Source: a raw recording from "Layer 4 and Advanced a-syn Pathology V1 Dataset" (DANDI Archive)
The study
Alpha-synuclein preformed fibrils, which seed Lewy-like aggregates, were injected into mouse primary visual cortex (V1), and neuronal calcium was imaged there in vivo. Scnn1a-Cre:GCaMP8s mice were imaged 3-6 months after injection; a separate Thy1-jRGECO1a group was studied at an advanced stage.

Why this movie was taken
It is one of many runs collected to follow V1 activity. Live mouse 1159, 3 months after injection; the file does not say whether it received fibrils or was a control. Two-photon imaging of GCaMP8s, targeted mainly to layer 4 excitatory neurons; it brightens when they fire and does not label aggregates. The run is labelled DG, read as drifting gratings; stimulus times are not stored. Left: fluorescence at fixed contrast. Right: dF/F in the same field against each pixel's 30th percentile in this clip, 0% (black) to +88% (white); fine speckle is noise, embossed edges are tissue motion. The clip is 59.6 s, 150 frames about 0.4 s apart, each averaging 4 raw frames at 10 Hz (raw 52-651 of 1500), so faster events are blurred. Frames were rigidly aligned, smoothed and downsized; bleaching was not corrected. Scale and depth are not recorded; orientation may be rotated or mirrored. The clip may be uneventful.

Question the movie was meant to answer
Which labelled V1 neurons, if any, change in calcium signal during a visual stimulation run, when, and where in the field?

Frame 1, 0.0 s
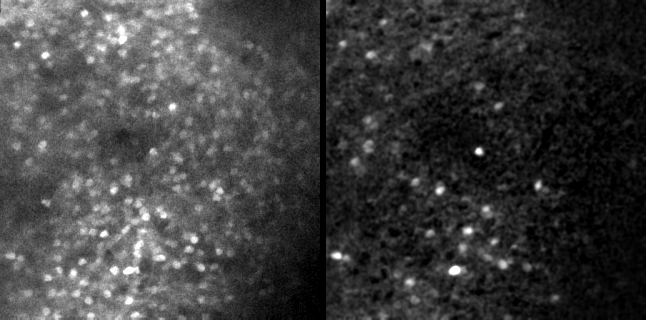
Scnn1a-Cre drives GCaMP8s mainly in layer 4 excitatory neurons, the cells that receive much of V1's visual input from the thalamus and pass it to other layers. When such a neuron fires, calcium enters through voltage-gated channels and binds the sensor, so its soma brightens and then dims as pumps and exchangers clear the calcium. In mouse V1, neighbouring cells often prefer different orientations, so a drifting grating should recruit a scattered subset that changes with its direction. The run can test whether that happens here, although without stimulus times no response can be tied to a grating. Nor can the sensor reveal aggregates or this animal's treatment.

At the start the network is already sparsely active. Hundreds of somata hold resting fluorescence, but only about two dozen stand clearly above their own baseline, most of them in the densely labelled half of the field, and a few are at or near the top of the scale. Many bright somata show little dF/F, so their brightness probably reflects sensor expression or steady calcium rather than a current burst. Active cells sit among silent neighbours, which suggests cell-specific firing rather than a synchronous wave. The dim flank is hard to judge, since weak signal there may hide activity.

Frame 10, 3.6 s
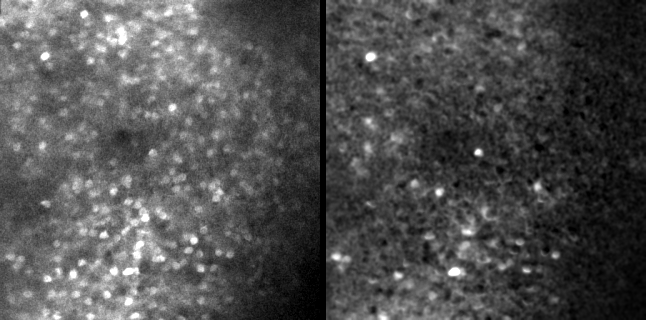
The active set is turning over cell by cell as some layer 4 neurons fall quiet and others fire. Many of the initial transients fade within about 1.2 s, as expected when firing slows and calcium is cleared. One soma in the densely labelled cluster instead stays near the top of the scale throughout, so it probably keeps firing, since GCaMP8s would otherwise dim.

A neuron near the upper edge of the labelled tissue brightens at 2.4 s and is very bright by 3.2 s, probably summing calcium from a burst. The neuron beside the dark central patch, which had dimmed, rises again by 3.2 s. Another in the lower cluster peaks at 2.4-3.2 s and is already fading. These staggered onsets could reflect grating tuning or spontaneous firing.

From 3.2 s the haze between somata also rises, by about a tenth across the field. The tissue had already shifted slightly at 2.0 s and barely moves as the haze climbs, so lateral movement explains the rise poorly. Shared activity in labelled dendrites and axons could produce it, as neuropil in mouse V1 is known to fluctuate coherently (PMC5519560), and so could a small change of depth.

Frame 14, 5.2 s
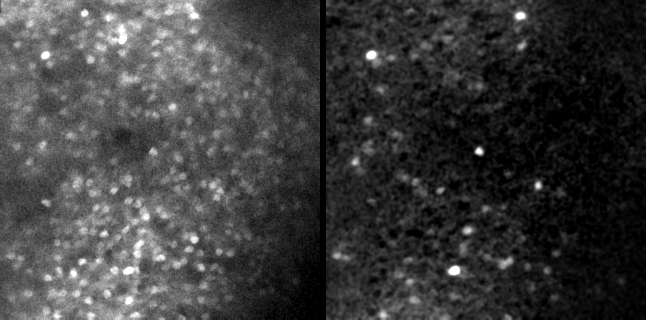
The tissue-wide signal subsides while a few layer 4 neurons stay active, separating cell-specific firing from the shared background. The haze between somata falls from about 4.4 s, mostly between 4.4 and 4.8 s, reaching even the sparsely labelled flank. Quieter dendrites and axons could explain this, as could a small change of depth; the tissue holds nearly the same lateral position during the fall.

The neurons near the upper edge, beside the dark patch and in the lower cluster remain strongly elevated against this falling background. Renewed spikes probably sustain them, because GCaMP8s loses half its single-spike signal in about 0.2 s in mouse brain (PMC10060165). The lower-cluster cell has now held its signal for over 5 s.

A different soma at the top margin rises at 4.4 s and is very bright by 4.8-5.2 s, so it was recruited as the background fell. A neighbour just below it rises weakly by 4.4 s, then partly fades but stays raised. Several cells below the dark patch also dim, though part of that may be the shared decline.

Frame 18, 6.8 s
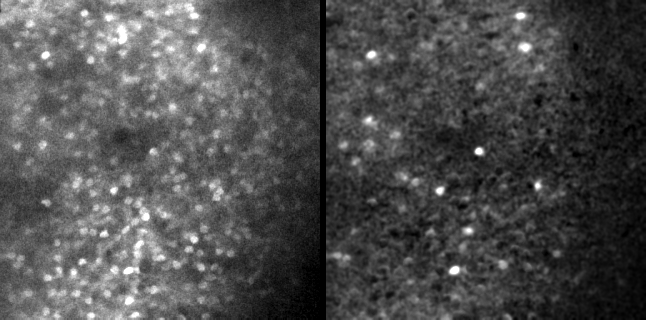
The layer 4 network recruits new neurons while older responders keep firing or wind down. Most of the change comes in the last 0.4 s. The soma just below the top-margin cell, or one touching it, jumps to very bright by 6.8 s after only a weak, persistent signal, probably a burst. A soma below the dark patch, modestly elevated since 5.6 s, also steps up at 6.8 s. To one side of the patch, a soma that had been moderately raised for several seconds climbs close to maximal.

The neuron beside the dark patch stays near maximal and the lower-cluster cell is still strong after almost 7 s, so both probably keep spiking. The neuron near the upper edge declines gradually, as if its firing rate is dropping.

The haze rises again at 6.8 s, by a similar 6-10% in the upper tissue, the lower cluster and the sparse flank. Coincident activity in labelled neurites could explain this along with the new somatic responses, as a grating onset might, but a small focus shift could contribute.

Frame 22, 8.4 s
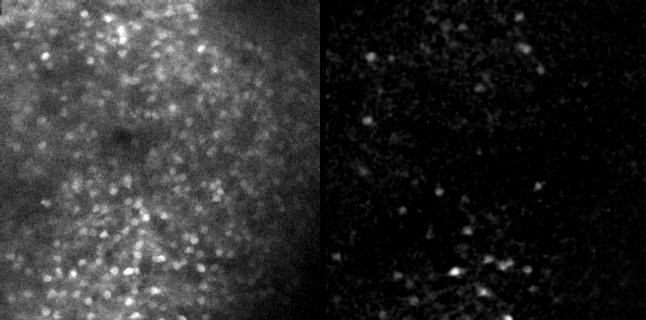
The layer 4 network hands activity from older responders to a new group in the lower cluster. The neuron beside the dark patch finally falls silent, dimming stepwise from near maximal at 6.8 s to almost baseline at 8.4 s. This gradual decline suggests its firing tapered off while calcium was cleared. The top-margin cell and the one below it also fade, as does the long-active neuron near the upper edge.

The lower-cluster cell still outlasts them, probably through renewed spikes. To one side of it, a soma or touching pair rises from 7.2 s and persists, while another at the bottom margin appears by 7.6 s. At 8.4 s several more neighbours emerge, all against a falling background, so they are probably firing. A change of preferred grating could recruit them, but so could spontaneous activity.

The haze stays partly raised until 8.0 s, then collapses within 0.4 s. It falls by roughly 10-15% in the upper tissue, lower cluster, dark patch and sparse flank alike. So even a drop suggests a change shared by the whole optical field, such as a small depth shift, and the tissue does shift slightly sideways at that moment; quieter neurites remain possible. Some somatic dimming at 8.4 s may therefore be shared.

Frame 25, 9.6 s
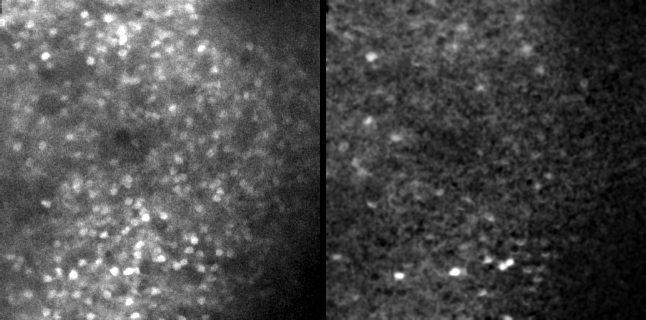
The newly recruited lower-cluster neurons now strengthen while some of their neighbours fall quiet, so the active set narrows to a few strong responders. The soma or pair noted earlier climbs from 8.8 s to near the top of the scale and by 9.6 s shows two adjoining peaks, so it is probably two neurons active together. On the opposite side of the long-active cell, a weakly raised soma jumps to near maximal at 9.2 s and holds, probably because of a burst with continued spiking. The long-active cell itself remains strong. The bottom-margin soma and one just above it fade by 9.2 s, though the bottom-margin soma partly recovers by 9.6 s.

The haze builds again from 8.8 s and rises most steeply by 9.6 s, reaching the sparse flank. Coincident neurite activity, perhaps grating-driven, could contribute. Cell edges in the lower tissue look displaced, but their displacement does not grow as the haze climbs, so lateral movement accounts for little of it. The soma appearing to one side of the dark patch at 9.2-9.6 s exceeds this local rise, so it is probably firing; smaller increases elsewhere are ambiguous.

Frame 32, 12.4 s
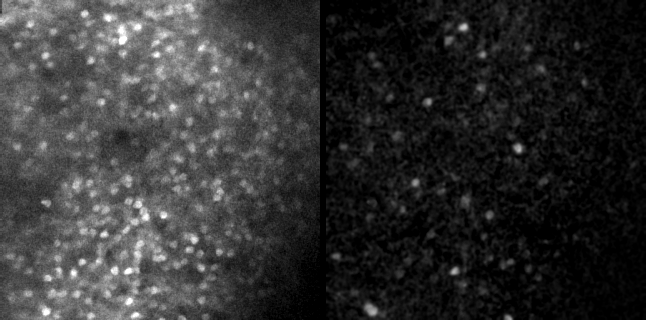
The layer 4 network shifts its activity from the lower cluster to neurons scattered across the field. The soma that jumped at 9.2 s dims sharply by 10.0 s, so its burst was brief. The adjoining pair fades in turn, one member still bright at 10.4 s, while the long-active cell stays near the top of the scale until about 11.2 s, then weakens but remains raised at 12.4 s.

A neuron in the upper tissue leads the new group, rising at 10.0 s and peaking near 10.4 s. Between 10.4 and 11.2 s several others become bright almost together: one above the dark patch, one beside it and two below it, while a top-margin soma already rising at 10.4 s strengthens. Such dispersed, near-coincident recruitment would fit a new grating, though a spontaneous network event could do the same.

The haze peaks at 11.2 s and has collapsed by 12.4 s. At its peak the tissue sits almost in its average position and displaced edges appear only from 11.6 s, so lateral movement does not explain the rise; shared neurite activity, coinciding with the somatic recruitment, is a better candidate. Many recruits outlast the haze as weaker, compact signals, which supports real firing followed by calcium clearance. A bottom-margin soma or touching pair rises from 11.6 s, peaks at 12.0 s and is still clear at 12.4 s.

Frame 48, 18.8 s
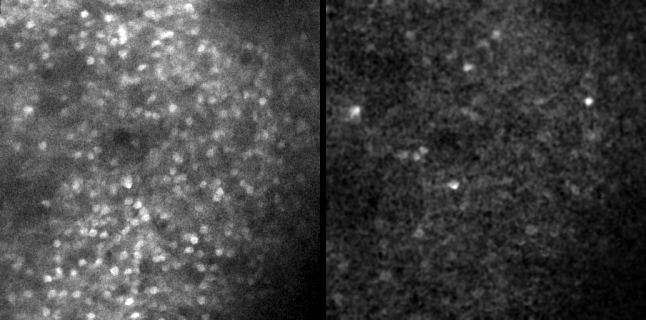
The layer 4 network falls into a lull of several seconds, then recruits a fresh, scattered set of neurons. By 13.6 s most of the previous group, including the bottom-margin soma or pair, has dimmed close to baseline, so firing had probably stopped and calcium was being cleared. One neuron beside the dark patch lingers until about 15.6 s, and a top-margin soma until about 15 s. A pause between gratings could produce this lull, but so could a spontaneous quiet period.

The haze rises again from 15.6 s with almost no somatic responses. This weakens the link between haze and local somatic firing. The tissue hardly moves sideways here, which leaves activity in neurites of cells outside the plane or a depth change as the likelier sources.

On the other side of the dark patch, a soma brightens by 16.8 s and persists, with close neighbours joining it by 18.8 s. By then a neuron at the lateral margin of the labelled tissue, another in the sparse flank and one below the dark patch are very bright. These compact signals far exceed the haze and appear without a shift of the tissue, so bursts are likely.

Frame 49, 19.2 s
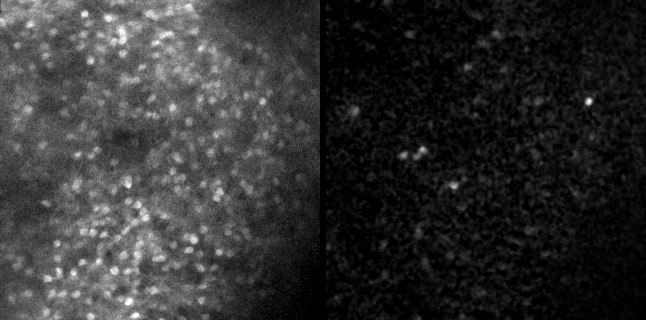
The layer 4 network keeps a small core of neurons active while the shared background collapses within 0.4 s, again in the sparse flank too. The fall is close to a tenth or more in every region, including the dark patch, while the tissue keeps its lateral position. So even a change could come from a small depth shift, from neurites falling quiet together, or both; sideways movement is not the cause.

The three neighbours beside the dark patch now stand out clearly. Two of them brighten against the falling background, so they are probably still firing, while the third roughly holds or dims slightly. The sparse-flank neuron stays near the top of the scale, and the one below the dark patch remains strong but somewhat weaker.

The neuron at the lateral margin and one above the dark patch lose most of their signal, several times more than the haze lost. A brief burst followed by fast calcium clearance would explain this.

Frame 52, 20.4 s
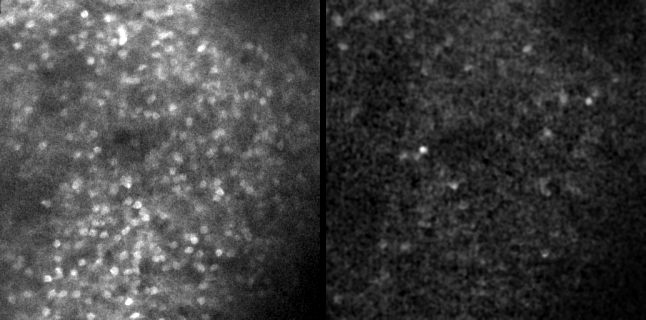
The active core winds down, then fires again, most strongly in one layer 4 neuron. By 20.0 s the three neighbours beside the dark patch, the cell below it and the sparse-flank neuron have all dimmed. They dim while the haze is rising, so the decline probably reflects slower firing and calcium clearance rather than a shared background drop. The lateral-margin neuron is near the local background by 19.6 s, which fits a brief response there.

At 20.4 s the member of the trio nearest the dark patch rebounds to near maximal, gaining about 30 points over the haze. Its two neighbours, the cell below the patch and the sparse-flank neuron rise at the same moment by roughly 10 points each. The large step points to a renewed burst in one cell, but the smaller, simultaneous gains leave room for a shared input to the whole core, along with some shared background change.

Several somata toward the sparse flank and near the top margin rise weakly from about 20.0 s. They may be new recruits, but the climbing haze leaves this uncertain.

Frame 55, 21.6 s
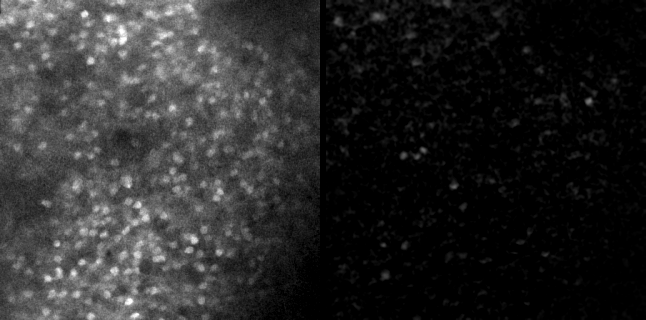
The burst beside the dark patch proves brief, and its two neighbours follow it before the whole field drops. The nearest member of the trio stays near maximal at 20.8 s, then dims sharply by 21.2 s while the haze remains, so its firing probably slowed and calcium was cleared. Its neighbours instead strengthen at 20.8 s and hold at 21.2 s. Shared input with different timing or strength in each cell is possible.

The sparse-flank neuron also regains strong signal by 21.2 s, and the one below the dark patch holds, so both probably keep firing. A lower-cluster soma emerges by 20.8-21.2 s, well above the haze.

By 21.6 s the haze has collapsed by about a tenth everywhere, without a sideways shift of the tissue, and these somata dim with it. Much of their fall may therefore be shared, through a focus shift or quieter neurites. Most weak candidates toward the sparse flank fade too, giving little support for recruitment, whereas top-margin somata remain slightly raised.

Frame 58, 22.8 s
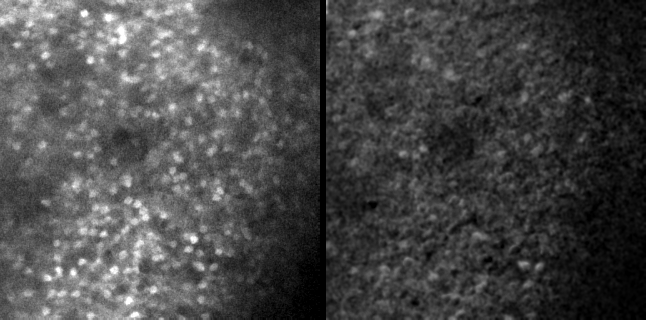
The layer 4 network slips into another quiet phase, then a shared signal rises across the whole labelled field within 0.4 s. From 21.6 to 22.4 s the nearest member of the trio beside the dark patch, the neuron below it and the sparse-flank neuron weaken while the haze stays low. Slower firing and calcium clearance explain this better than a shared drop, although the trio remains slightly raised and its far member holds.

At 22.8 s the haze jumps by close to a fifth, in proportion to resting fluorescence in the dense tissue and the dark patch alike, and somewhat less in the sparse flank. A surge in neurite activity, perhaps at a grating onset, could do this. However, the tissue also shifts at that moment and some cell edges fall below baseline, so movement or a focus shift probably contributes. The trio barely exceeds this rise, giving little evidence of new firing.

Two adjacent somata in the lower tissue rise more clearly above it and are the best candidates for new responses; softer patches in the upper tissue are ambiguous.

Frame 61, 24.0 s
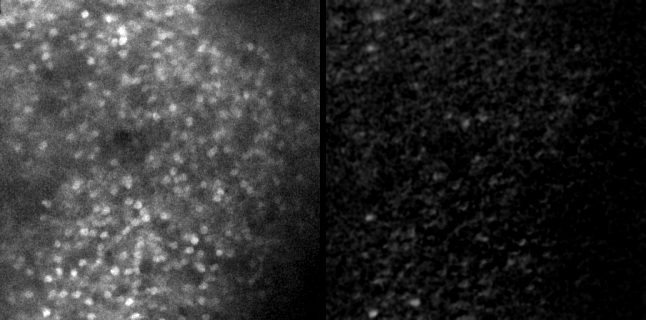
The shared rise passes within about a second, leaving a small, scattered set of layer 4 neurons weakly to moderately active. The haze peaks at 23.2 s, most strongly in the upper tissue, eases by 23.6 s and is nearly gone at 24.0 s, including in the sparse flank. Neurite activity could contribute. The tissue moves at both the start and the end of this episode, but it is most displaced at 24.0 s, when the haze has gone, so lateral movement alone does not set the haze level.

The two lower-tissue candidates at 22.8 s turn into edge-like streaks and then disappear with the haze, so the case for new firing there is now weak. The trio beside the dark patch also fades to near baseline, which fits calcium clearance.

A soma in the upper tissue persists from 23.2 s. Others just above the dark patch, in the lower cluster's lateral part and at the bottom margin persist from 23.6 s. At 24.0 s a second bottom-margin soma stands out, with faint neighbours above the dark patch. Their persistence through the collapse favours modest, cell-specific firing, whether grating-driven or spontaneous.

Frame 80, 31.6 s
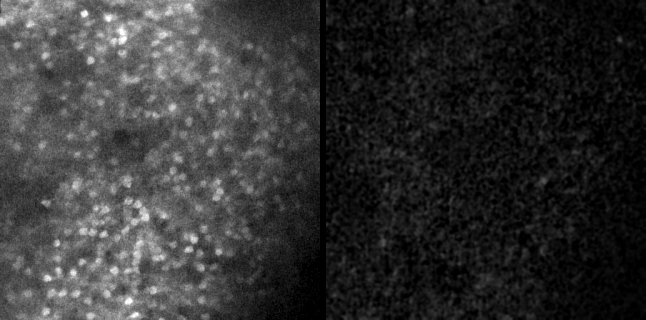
Layer 4 enters its longest quiet stretch so far, with sparse, mostly weak firing and one clear exception. The group seen at 24.0 s disperses: by 25.2 s a pair near the dark patch, a soma toward the sparse flank and a few lower-cluster somata are modestly raised, and by 26.4 s almost all of the field is at or below baseline. Fewer spikes and calcium clearance would explain the somatic decline, perhaps between gratings, though the slow loss of resting fluorescence through the clip also lowers the reading.

From 27.6 s one of the bottom-margin somata active at 24.0 s flares, peaking at 28.0-28.4 s after being undetectable at 25.2 and 26.4 s, so this is probably a new burst. It is weak at 29.2 s and gone by 30.4 s. An upper-tissue soma also appears at 29.2 s, peaks near 29.6 s, then fades.

The haze rises briefly at 26.0 and 28.0 s and returns faintly at 30.8 and 31.6 s with little somatic recruitment. The tissue is near its average position at 28.0 and 31.6 s, so lateral movement does not explain these rises; out-of-plane neurites or a small focus shift remain possible.

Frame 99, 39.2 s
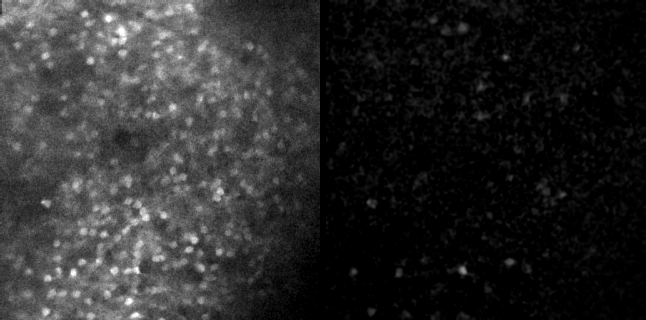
Layer 4 breaks its quiet stretch with a small set of cell-specific responses, building from the lower cluster to the upper tissue. The faint haze and weak lower-cluster signals at 32.8 s give way at 34.0 s to a field almost wholly at or below baseline. The tissue, dark patch and flank all dim to about 15-20% below their average, and the tissue shifts as it enters and leaves this trough, so a focus shift is likely, perhaps with quieter neurites.

At 35.2 s a few lower-cluster neurons and an isolated soma at the cluster's lateral margin respond. The isolated soma is undetectable at 36.8 s and back by 38.0 s, so it probably fires in separate episodes, although the whole field also dips at 36.8 s. A lower-cluster neuron flares at 36.4 s, stands alone at 36.8 s, and is strong again at 37.6-38.0 s before dimming sharply, probably two bursts. One to its side strengthens by 39.2 s, when the tissue is well aligned, so that gain is probably real.

Upper-tissue somata appear at 37.6-38.0 s as the haze rises and outlast its fall, favouring real firing; top-margin neurons join by 38.8 s. A grating onset or spontaneous activity could explain this.

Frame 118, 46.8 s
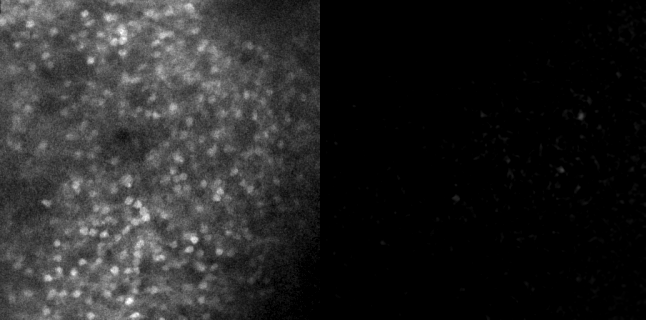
Layer 4 activity stays confined to a few neurons that take turns, then the whole field falls below baseline. The upper-tissue responders of 39.2 s have mostly faded by 41.6 s, so they were probably not sustained. A different lower-cluster soma is active at 40.0-41.6 s. The isolated soma at the cluster's lateral margin is strong at 41.2-42.4 s, weakens, then partly returns at 44.8-45.6 s, supporting its separate firing episodes.

A neuron toward the sparse flank flares at 43.2 s, weakens at 44.4 s and is strong again at 45.6 s, suggesting two bursts. Meanwhile another lower-cluster soma rises at 42.0 s, peaks near 42.8 s and persists weakly to 45.6 s, a soma at the lateral margin far from the flank is raised at 42.4 s and again at 44.4-45.2 s, and a bottom-margin soma flares at 44.4 s. Whether gratings drive these responses is unknown.

The haze rises at 40.4 s, mostly in the lower tissue, and again at 44.8-45.2 s. At 46.4 s all regions sink together to about 17% below their average, and by 46.8 s the sparse flank recovers ahead of the rest, so weak traces show there first, including that neuron. So even a drop, begun with a small tissue shift at 46.0 s, suggests a focus change on top of calcium clearance, so it does not prove the network is silent.

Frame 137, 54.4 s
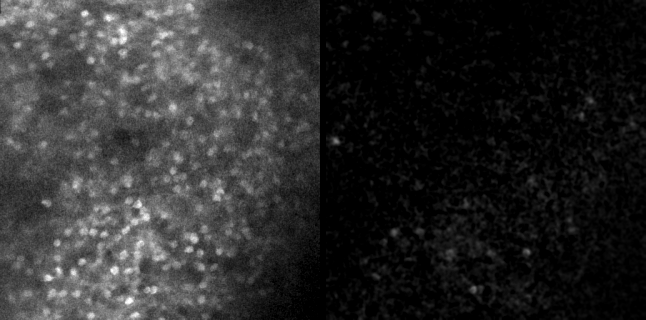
Layer 4 stays nearly quiet, with a few neurons firing in short, separate episodes. A soma just beside the dark patch responds at 48.0 s, is weak or undetectable from 49.2 to 51.2 s, returns more strongly at 52.0-52.4 s and is fading at 53.2 s, so it probably fired twice with calcium cleared in between. The sparse-flank neuron that was active at 18.8-21.6 s flares again at 48.8 s, is still strong at 49.2 s and weakens by 50.4 s; a lower-cluster soma follows it, peaking near 49.6 s. One lower-cluster soma appears at 54.4 s with a few modest neighbours. At the lateral margin far from the sparse flank, a soma that had been raised at 42-45 s returns weakly from 51.6 s and strengthens by 54.4 s, suggesting continued firing. Gratings or spontaneous activity could drive any of these.

The haze favours the upper tissue at 50.4-52.0 s, nearly vanishes at 53.2 s, then returns in the lower tissue and sparse flank. This shifting gradient argues against one uniform network-wide response; focal tilt or regional activity in neurites could produce it. Focus loss or bleaching may hide weaker firing.

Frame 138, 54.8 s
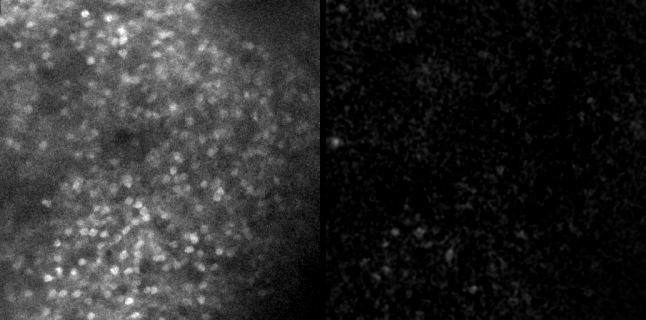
Layer 4 stays nearly quiet, and the few responses of the last moment shrink further. The lower-cluster soma that had appeared falls to near baseline within 0.4 s, losing more signal than the haze around it. A brief burst followed by fast calcium clearance would fit, although a focus shift could deepen the drop. A bottom-margin soma and the faint cells toward the sparse flank weaken too.

The soma at the opposite lateral margin remains clearly raised, so it is probably still spiking. Two neurons in the lateral part of the lower cluster also hold modest signal. Because these cells persist while others fade, the decline is not purely a shared loss of fluorescence.

The haze drains a little from the lower tissue and sparse flank while the upper tissue changes little or rises slightly. Focal tilt or regional neurite activity could cause this reversal, so a faint rise in one top-margin soma is not secure evidence of firing.

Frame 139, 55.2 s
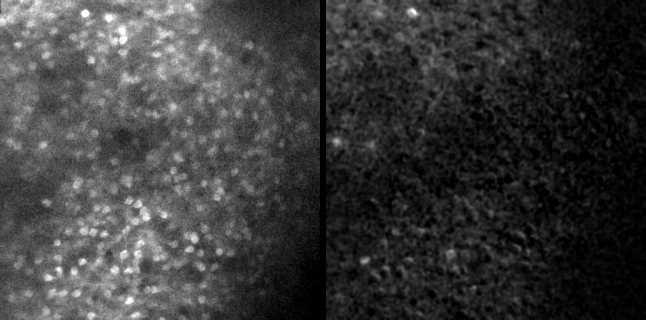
One top-margin layer 4 neuron now probably fires, while a shared signal rises through the labelled tissue within 0.4 s. The soma was only faintly raised at 54.8 s and is now the strongest compact signal in the field, well above the surrounding haze, which supports its faint rise as possible early firing. The lateral-margin soma stays raised and is probably still spiking, while a weaker soma appears next to it, toward the dark patch.

In the lower cluster, the two modestly active lateral neurons fade into the background, and a different soma near that side emerges about 35 points above the haze. It lies where a soma peaked near 49.6 s, so it is probably that cell firing again, although displaced cell edges all around make the fading of its neighbours uncertain.

The haze is strongest in the upper tissue and weak in the sparse flank. Neurite activity, perhaps grating-driven, could contribute, but many cells show embossed edges or dark gaps below baseline, so tissue movement probably accounts for part of it.

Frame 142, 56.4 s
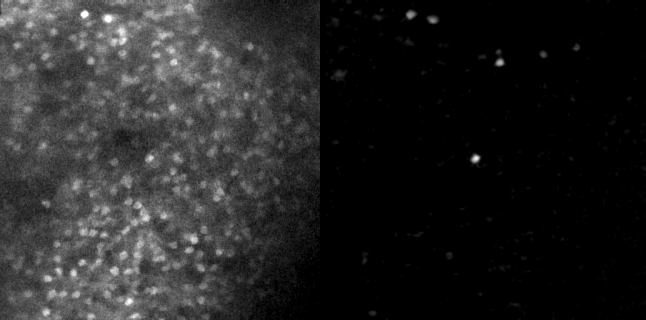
Layer 4 recruits a small group of neurons in quick succession, mostly in the upper tissue, as the shared signal disappears. A soma just beside the dark patch, toward the sparse flank, appears at 55.6 s and keeps brightening through 56.4 s despite the falling haze, so it is probably still spiking. An upper-tissue neuron, faint at 55.6 s, jumps to near maximal at 56.0 s together with a second top-margin soma and weaker cells toward the sparse flank. Such near-coincident, scattered onsets could reflect a new grating or a spontaneous event.

The first top-margin neuron stays raised but dims after 55.6 s, supporting real firing there. The lateral-margin soma fades to near baseline by 56.4 s, so its firing has probably stopped. The lower-cluster candidate strengthens at 55.6 s, then fades within 0.8 s, which fits a brief burst.

The haze leaves the sparse flank and lower tissue first, then vanishes by 56.4 s. The displaced edges soften by 56.0 s, so tissue settling probably contributes, and some somatic dimming at 56.4 s may be shared.

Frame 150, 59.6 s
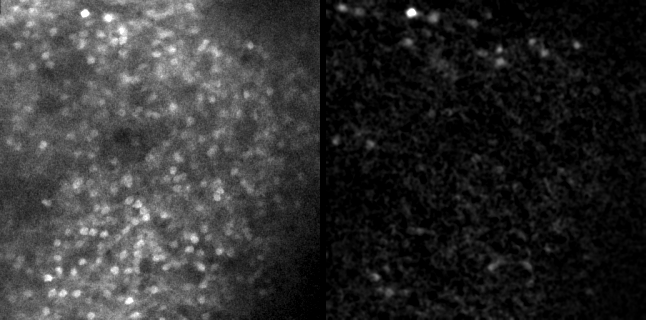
Layer 4 activity shifts toward the top margin as older responders wind down, and the clip ends with a few neurons still active. The soma beside the dark patch fades to about half by 57.6 s and is nearly gone by 58.0 s, although the haze is not falling, so its firing probably slowed and calcium was cleared. The upper-tissue neuron of 56.0 s stays moderately raised. One of the two top-margin neurons dims until 56.8 s, then climbs to near maximal by 58.0 s and holds to the end, probably through continued spiking, while the other peaks at 58.0 s and stays weaker.

A soma just below them and one at the lateral margin emerge by 57.2-57.6 s, peak near 58.0 s and outlast the haze. The latter is probably the earlier lateral-margin cell firing again. More somata toward the top corner and sparse flank appear by 58.0-58.4 s, while two lower-cluster cells rise modestly from about 58.4-58.8 s and hold to the end. Gratings or spontaneous activity could drive these staggered responses.

The haze is strongest in the upper tissue at 58.0 s, falls, then returns faintly at 59.6 s. Edge-like arcs in the lower cluster mark slightly displaced cells there and are not secure evidence of firing.

